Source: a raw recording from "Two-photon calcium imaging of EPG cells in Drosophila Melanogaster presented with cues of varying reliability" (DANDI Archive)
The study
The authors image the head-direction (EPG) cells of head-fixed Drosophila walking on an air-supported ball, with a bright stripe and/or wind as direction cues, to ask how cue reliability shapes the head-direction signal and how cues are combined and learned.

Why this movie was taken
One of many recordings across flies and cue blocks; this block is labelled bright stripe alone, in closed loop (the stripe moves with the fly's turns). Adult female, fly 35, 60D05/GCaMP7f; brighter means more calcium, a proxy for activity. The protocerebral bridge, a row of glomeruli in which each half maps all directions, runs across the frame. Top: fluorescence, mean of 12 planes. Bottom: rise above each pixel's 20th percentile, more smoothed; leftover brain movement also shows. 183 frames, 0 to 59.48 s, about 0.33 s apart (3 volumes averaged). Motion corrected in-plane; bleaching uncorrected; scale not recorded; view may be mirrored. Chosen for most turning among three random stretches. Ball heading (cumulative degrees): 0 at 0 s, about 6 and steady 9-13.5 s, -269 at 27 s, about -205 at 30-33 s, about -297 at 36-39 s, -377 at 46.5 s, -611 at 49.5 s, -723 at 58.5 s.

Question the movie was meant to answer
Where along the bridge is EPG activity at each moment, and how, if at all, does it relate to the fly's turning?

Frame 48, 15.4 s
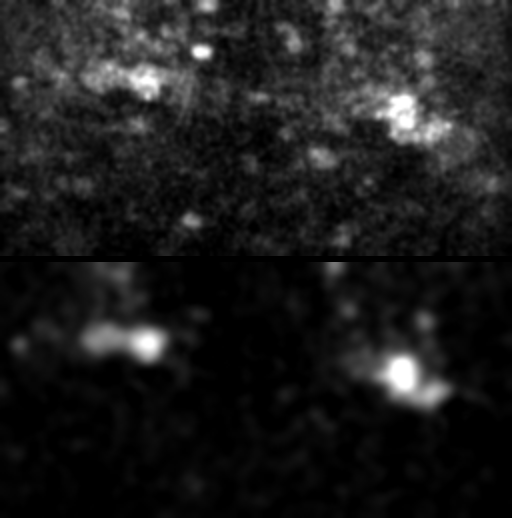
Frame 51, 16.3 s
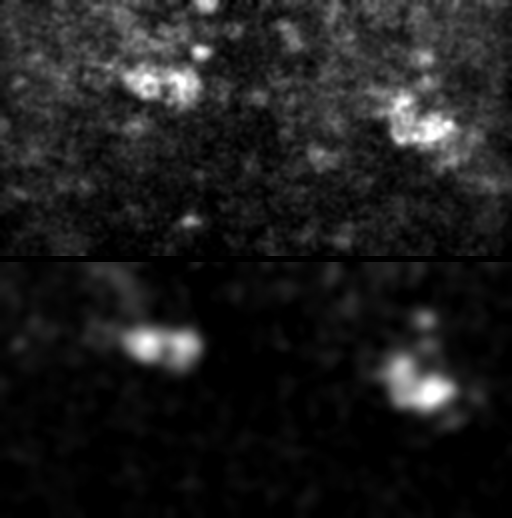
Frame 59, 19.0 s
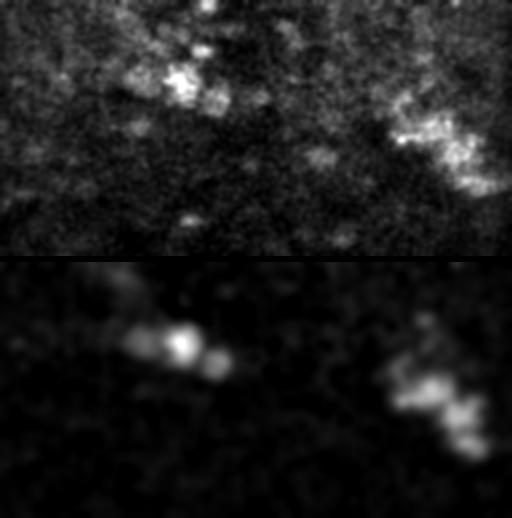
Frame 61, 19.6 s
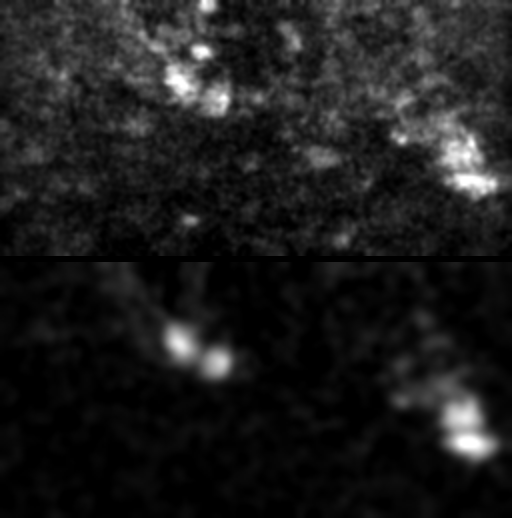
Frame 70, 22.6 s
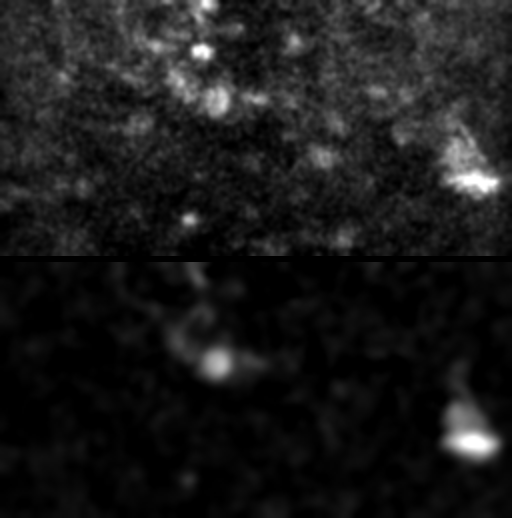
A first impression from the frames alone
The second lap broadly retraces a warped heading map, so the apparent gain loss may depend on heading rather than drift. Seen: 48.4 s (heading just beyond -450, equivalent to -90) resembles 18.6 s (between -70 and -158). The pattern at 50.0 s (near -611, equivalent to -251) resembles 25.5-27 s (approaching -269), and 54.3 s (about -656, equivalent to -296) resembles the 36-39 s pattern at -297. In both laps a wide range of headings is squeezed into the outermost and medial glomeruli, while headings from about 0 to -70 move the bump almost one for one. Inference: the map is reproducibly non-uniform. This challenges the summary's reading that the offset slid by more than 100 degrees. Possible causes are a gap or weak zone in the visible stripe path, uneven learned ring-neuron weights, or unequal sampling of headings. Matches are imperfect by roughly half a glomerulus near -190 to -205.

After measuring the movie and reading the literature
Second compass lap only partly retraces the first
In one fly, the compass activity returned to about the same place on its second turn for some directions, but at the direction where the clip started it ended about a third of a circle away, so a fixed warped map alone does not explain this one-minute clip.

What could not be tested comes first. The claim needs bump phase against true stripe angle over the whole block and the fly's other blocks. I had one minute, about two laps, of one fly, with ball heading every 1.5 s, chosen for most turning. No model is proven here.

The claim is that the second lap retraces a warped but fixed heading map, so lost gain belongs to headings rather than to a sliding offset. I straightened the bridge, scaled each glomerulus and decoded bump phase. Headings are -heading mod 360.

The retracing is real in part. In 3 of 3 heading bins between 235 and 300 deg the laps agree; paired samples differ by 0-24 deg. But by then the offset had settled, and holding it near -30 deg predicts these frames almost as well (0.90 against 0.95 for the map).

Near heading zero the laps disagree in 2 of 2 decidable bins. The bump lay in L7-L6 at 7.5-13.5 s and in L8/L1 at 58.5 s, about 120 deg away; even 0 s and 7.5-13.5 s differ by 66 deg. The held offset fits the last ten frames (0.88), the map does not (-0.39). These are few visits, yet they show the offset shift that the finding doubts.

Heading-specific compression is suggested, not established. The near zone had higher local gain in 12 of 12 analysis variants, but the interval excluded zero in one. Neither zone is one for one. Dim medial glomeruli and the frame edge exaggerate the squeeze by eye.

Several measurements favour the map: the fast turn at 48.4-49.3 s, more so with a calcium lag, and comparable or lower median prediction error. At 46.7-48.4 s the bump split between L8/R1 and the first-lap position at L6-L5/R3-R4, and the latter took over. Stored anchoring to the stripe therefore probably contributes. A second, marginal split came at 59.2-59.5 s; only 3 of 48 frames near heading zero were double. Plane and volume averaging could not create six successive double frames, though z-motion is not excluded.

None of 4 other movies clearly shows a warp, but a slow offset does not clearly beat a map there either, and headings cannot be aligned between clips.

The source paper summarises offset variability as encoding accuracy and reports individual differences. Drift and low-frequency shifts are known (PMC5440168), as is remapping in a few flies (PMC12724720). I judge this mainly an ordinary shifting offset (about 65%). What remains is one split-bump episode, cause untested.

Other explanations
1. Fixed non-uniform map as the whole story (about 12%). For: 3 of 3 bins at 235-300 deg, fast turn at 48.4-49.3 s, near-zone gain higher in 12 of 12 variants. Against: 0 of 2 bins near zero; gain difference clear in 1 of 12.
2. Two competing anchorings near heading zero (about 10-13%). For: L8/R1 and L6-L5/R3-R4 both at or above 0.3 in both bridge halves in frames 144-149 and, barely, 182-183. Against: only 2 episodes; just 3 of 48 frames within 30 deg of heading zero are double by this threshold; none in the first 18.5 s.
3. Anatomical sampling. About six clear right glomeruli before the frame edge, dim medial ones, a very bright outermost right one. Exaggerates the squeeze by eye, and raw fluorescence gives a different direction for the 46.5 s jump. Does not explain left-half mismatch (left-only 117 deg).
4. Gap in the stripe path. Methods: 360 deg panorama, one of 12 top-row panels missing. Too small for a 170 deg range; true stripe angle not available.
5. Processing. The 12-plane mean and 3-volume average could blur a move within one 0.33 s frame, but not six consecutive double-peaked frames; residual z-motion cannot be excluded, though both halves change together. Heading sampled each 1.5 s blurs fast turns, so fast-turn frames are the least secure. The excerpt was chosen for most turning, so its gain and drift may not represent the block.

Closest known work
Nearest opened: PMC12321575 (passages), same data set. Same: imperfect, fly-dependent stripe tracking measured as offset variability. Differs: no lap-by-lap phase against heading in the passages read.
PMC5440168 (opened, passages): E-PG bump tracks heading in darkness with drift and 'larger, low frequency shifts'; drifting preferred headings occasionally in P-ENs; model bump velocity saturates. Same kind of deviation, no warped map.
PMC12724720 (opened, passages): stripe offset usually consistent and recalled, a small subset of flies remaps, drift in darkness. No heading-dependent gain.
PMC11446847 (opened, few passages): ER visual inputs; a possible substrate, untested here.
PMC5328262, PMC11349202 (abstracts only): compass models.
PMC4704792, PMC7753972, PMC8115876: tried, not in the open collection, so prior description there is unchecked.
Left as new: only the description of one split-bump episode and one lap comparison in one fly.

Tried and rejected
Raw-fluorescence decoding: biased by glomerulus brightness. Harmonic fixed maps: worse in lap-1 hold-out, a test that handicaps them. Linear drift into lap 2: poor. Equal gain in both zones: withdrawn after matched step selection. Lags of 0.33 and 0.66 s: final segment unchanged, fast turn moves towards the map. Arena gap as a cause: too small. Fifth other movie (fly 33, stripe): not opened, its headings span too little.

